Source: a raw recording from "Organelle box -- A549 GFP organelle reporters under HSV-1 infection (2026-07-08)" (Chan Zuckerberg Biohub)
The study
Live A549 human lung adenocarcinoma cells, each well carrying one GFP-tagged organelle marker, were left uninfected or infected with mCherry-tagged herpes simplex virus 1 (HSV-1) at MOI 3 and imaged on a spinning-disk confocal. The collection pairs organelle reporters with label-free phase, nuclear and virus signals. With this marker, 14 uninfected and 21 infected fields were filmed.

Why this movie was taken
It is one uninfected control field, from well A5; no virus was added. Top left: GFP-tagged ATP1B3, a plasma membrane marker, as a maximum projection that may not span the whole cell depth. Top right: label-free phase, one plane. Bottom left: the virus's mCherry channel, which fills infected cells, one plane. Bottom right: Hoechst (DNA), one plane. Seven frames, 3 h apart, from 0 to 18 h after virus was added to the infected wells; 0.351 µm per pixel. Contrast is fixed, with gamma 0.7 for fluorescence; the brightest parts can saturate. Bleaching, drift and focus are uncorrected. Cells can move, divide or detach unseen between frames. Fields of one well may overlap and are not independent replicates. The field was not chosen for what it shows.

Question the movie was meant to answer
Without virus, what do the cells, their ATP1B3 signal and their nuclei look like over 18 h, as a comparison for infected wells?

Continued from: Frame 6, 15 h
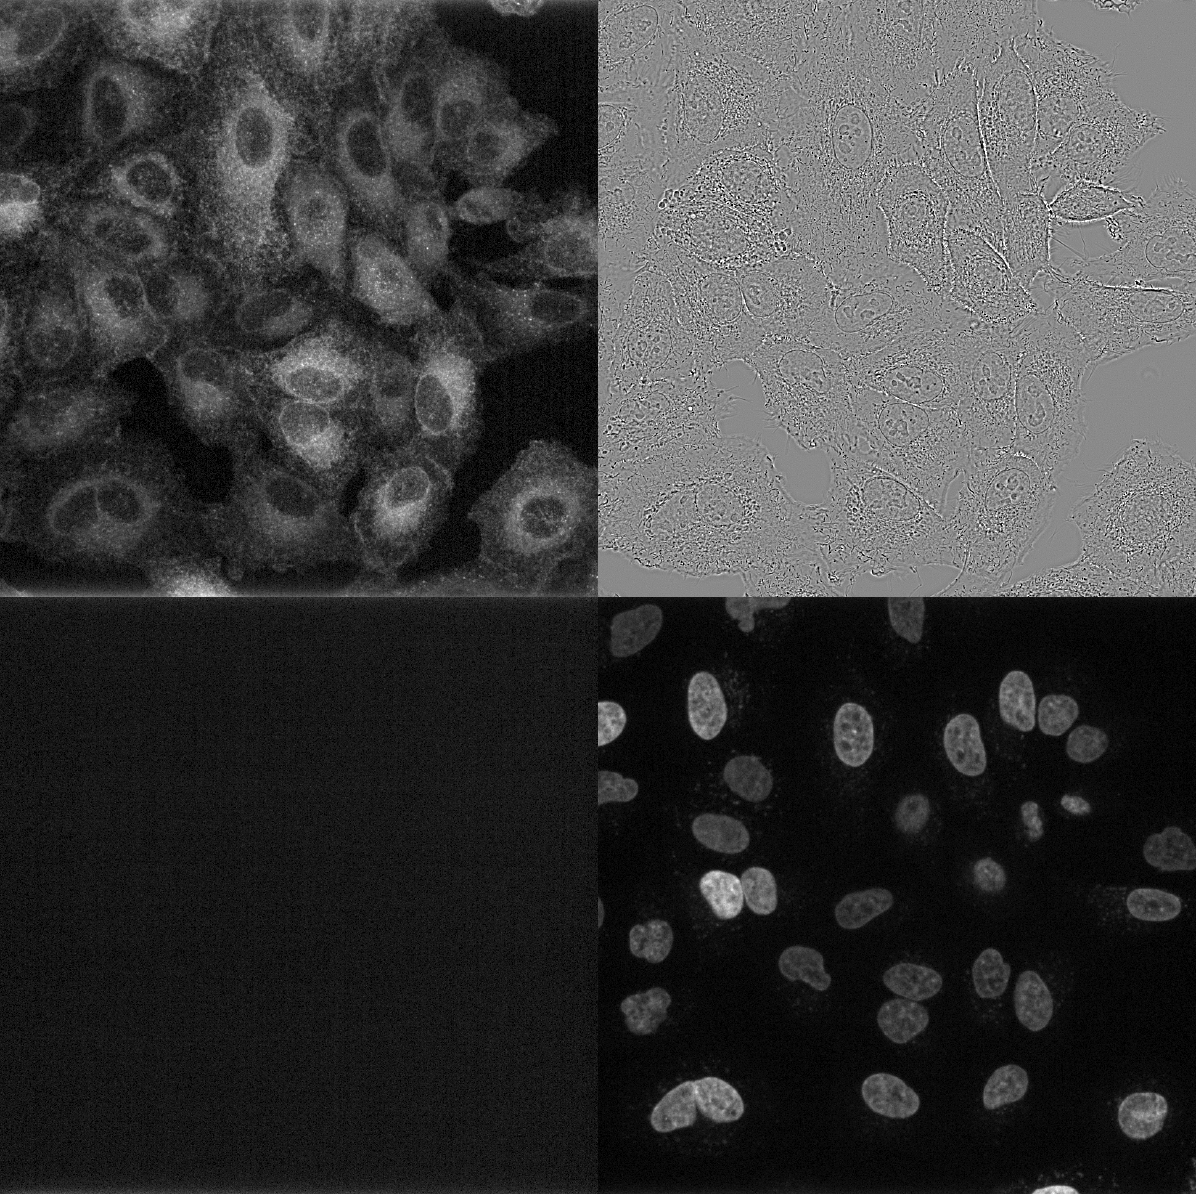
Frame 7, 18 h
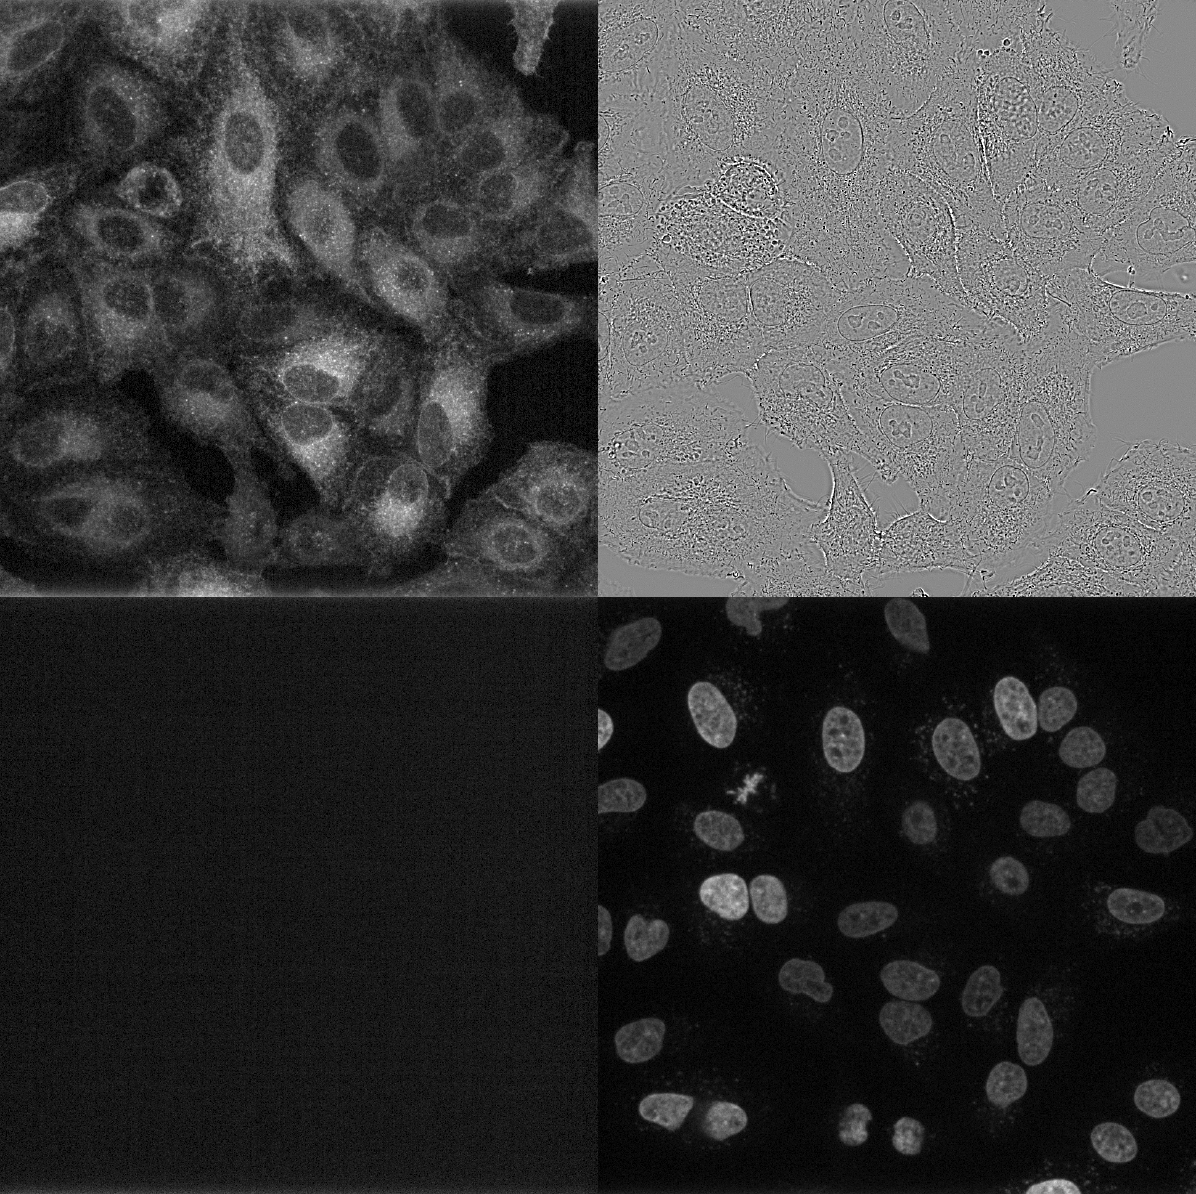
The uninfected sheet is still proliferating at 18 h. One interphase nucleus has condensed into an irregular cluster of chromosomes with projecting arms, probably prometaphase. Its cell has rounded, and ATP1B3-bearing membranes encircle the chromosomes.

Two other cells have divided unseen, each replacing one large nucleus with two smaller ones. One pair, at the lower border, has small, compact nuclei in cells still contracted and refractile, with open gaps beside them, probably because mitotic rounding pulled on their neighbours. The other pair has respread, with ATP1B3 marking the new boundary between them.

The compact daughters seen at 15 h now have larger, rounder nuclei as chromatin decondenses, and their spreading helps fill nearby space. One lobed post-mitotic nucleus is now a smooth oval while the other keeps a notch, so lobing after mitosis can be transient. The formerly bridged nuclei have parted, about 20 µm between centres, with no visible thread. The line that lay between them has gone too: one perinuclear ATP1B3 pool fills the space, with no membrane crossing it. This favours a single binucleate cell whose division failed or reversed, although a faint border could be missed.

mCherry stays at background throughout, so infected wells should be compared with a migrating, dividing population rather than a static one.

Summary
In this virus-free sheet, A549 cells crawl, hold contacts and divide. ATP1B3, a Na⁺/K⁺-ATPase β subunit, marks their surfaces and contacts and a perinuclear pool, probably ER and Golgi. From 0 to 6 h migration dominated: cells closed gaps, one reached an isolated neighbour through a long process, and two nuclei joined by a chromatin bridge were pulled from about 15 to 33 µm apart by 3 h and held there at 6 h. By 9 h that bridge was gone and two mid-sheet cells had probably divided, although only three of their four daughter nuclei could be found from 12 h. At 12 h one cell was in anaphase and another apparently in metaphase, both rounded and tethered by retraction fibres. By 15 h both pairs of daughters had interphase nuclei and had respread, and further cells had divided. At 18 h one cell was in prometaphase and two more pairs of daughters had appeared. Three mitoses were caught directly; about seven are inferred. Nuclei in view rose from roughly 30 to 38, and cell cover from about 65 to 87% of the field, although cells also cross the borders.

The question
Clearly for this field, partly for the uninfected condition. Without virus, cells stay mostly adherent, migrate, round briefly to divide and respread (12–18 h). ATP1B3 keeps the same broad distribution, varying between cells. Its mean per cell-covered area falls by about a quarter by 12 h and then stays level, while the field total ends where it began; spreading and bleaching could both contribute, so this is not a sheet-wide loss. Most nuclei remain oval with textured chromatin and nucleoli; lobed, paired, stretched or condensed nuclei also occur, and some cells carry bead-like edges in phase for hours (3–9 h), so none of these alone indicates infection. Cytoplasmic Hoechst specks become about five times more numerous. mCherry stays at background in every frame. Two other uninfected fields, one from another well, show the same rising cover, dimmer ATP1B3 per area and flat mCherry. In one infected field checked for contrast, mCherry rises from 9 h, cell cover shrinks and ATP1B3 falls by about 70% per area. Limits are 3 h intervals and single-plane Hoechst with uncorrected focus and bleaching, which make small intensity differences unreliable.

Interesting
1. A chromatin bridge spans two nuclei, short at 0 h and stretched at 3 and 6 h; they press together by 9 h and separate by 18 h with one ATP1B3 pool and no membrane line between them. A binucleate cell is favoured, as after failed abscission in other human cells (PMC5192180). The bridge is certain, its fate is not. Imaging every few minutes with H2B, lamin and membrane reporters, then staining for γH2AX and cGAS, would test for rupture, fusion and DNA damage.

2. The bright nuclear pair stays adjacent and undivided for 18 h while many neighbours divide, as two cells with a lasting ATP1B3 boundary. Their brightness diverges: one nucleus keeps its Hoechst signal while the other loses roughly a third between 9 and 18 h with little change in area and no division. Dye retention or focus therefore contributes, and brightness cannot be read as DNA content. They could be arrested sisters; that is a guess. Longer tracking with a FUCCI reporter, integrated DNA content and an ABCG2 inhibitor would help.

3. The cell that reached anaphase at 12 h already had a strong perinuclear ATP1B3 pool from 0 h, and its respread daughters keep it at 18 h, while the metaphase cell did not brighten on rounding. Inherited expression or slow export is more plausible than rounding. Confidence is moderate; surface labelling, ER/Golgi co-markers and lineage-resolved volumetric imaging would test it.

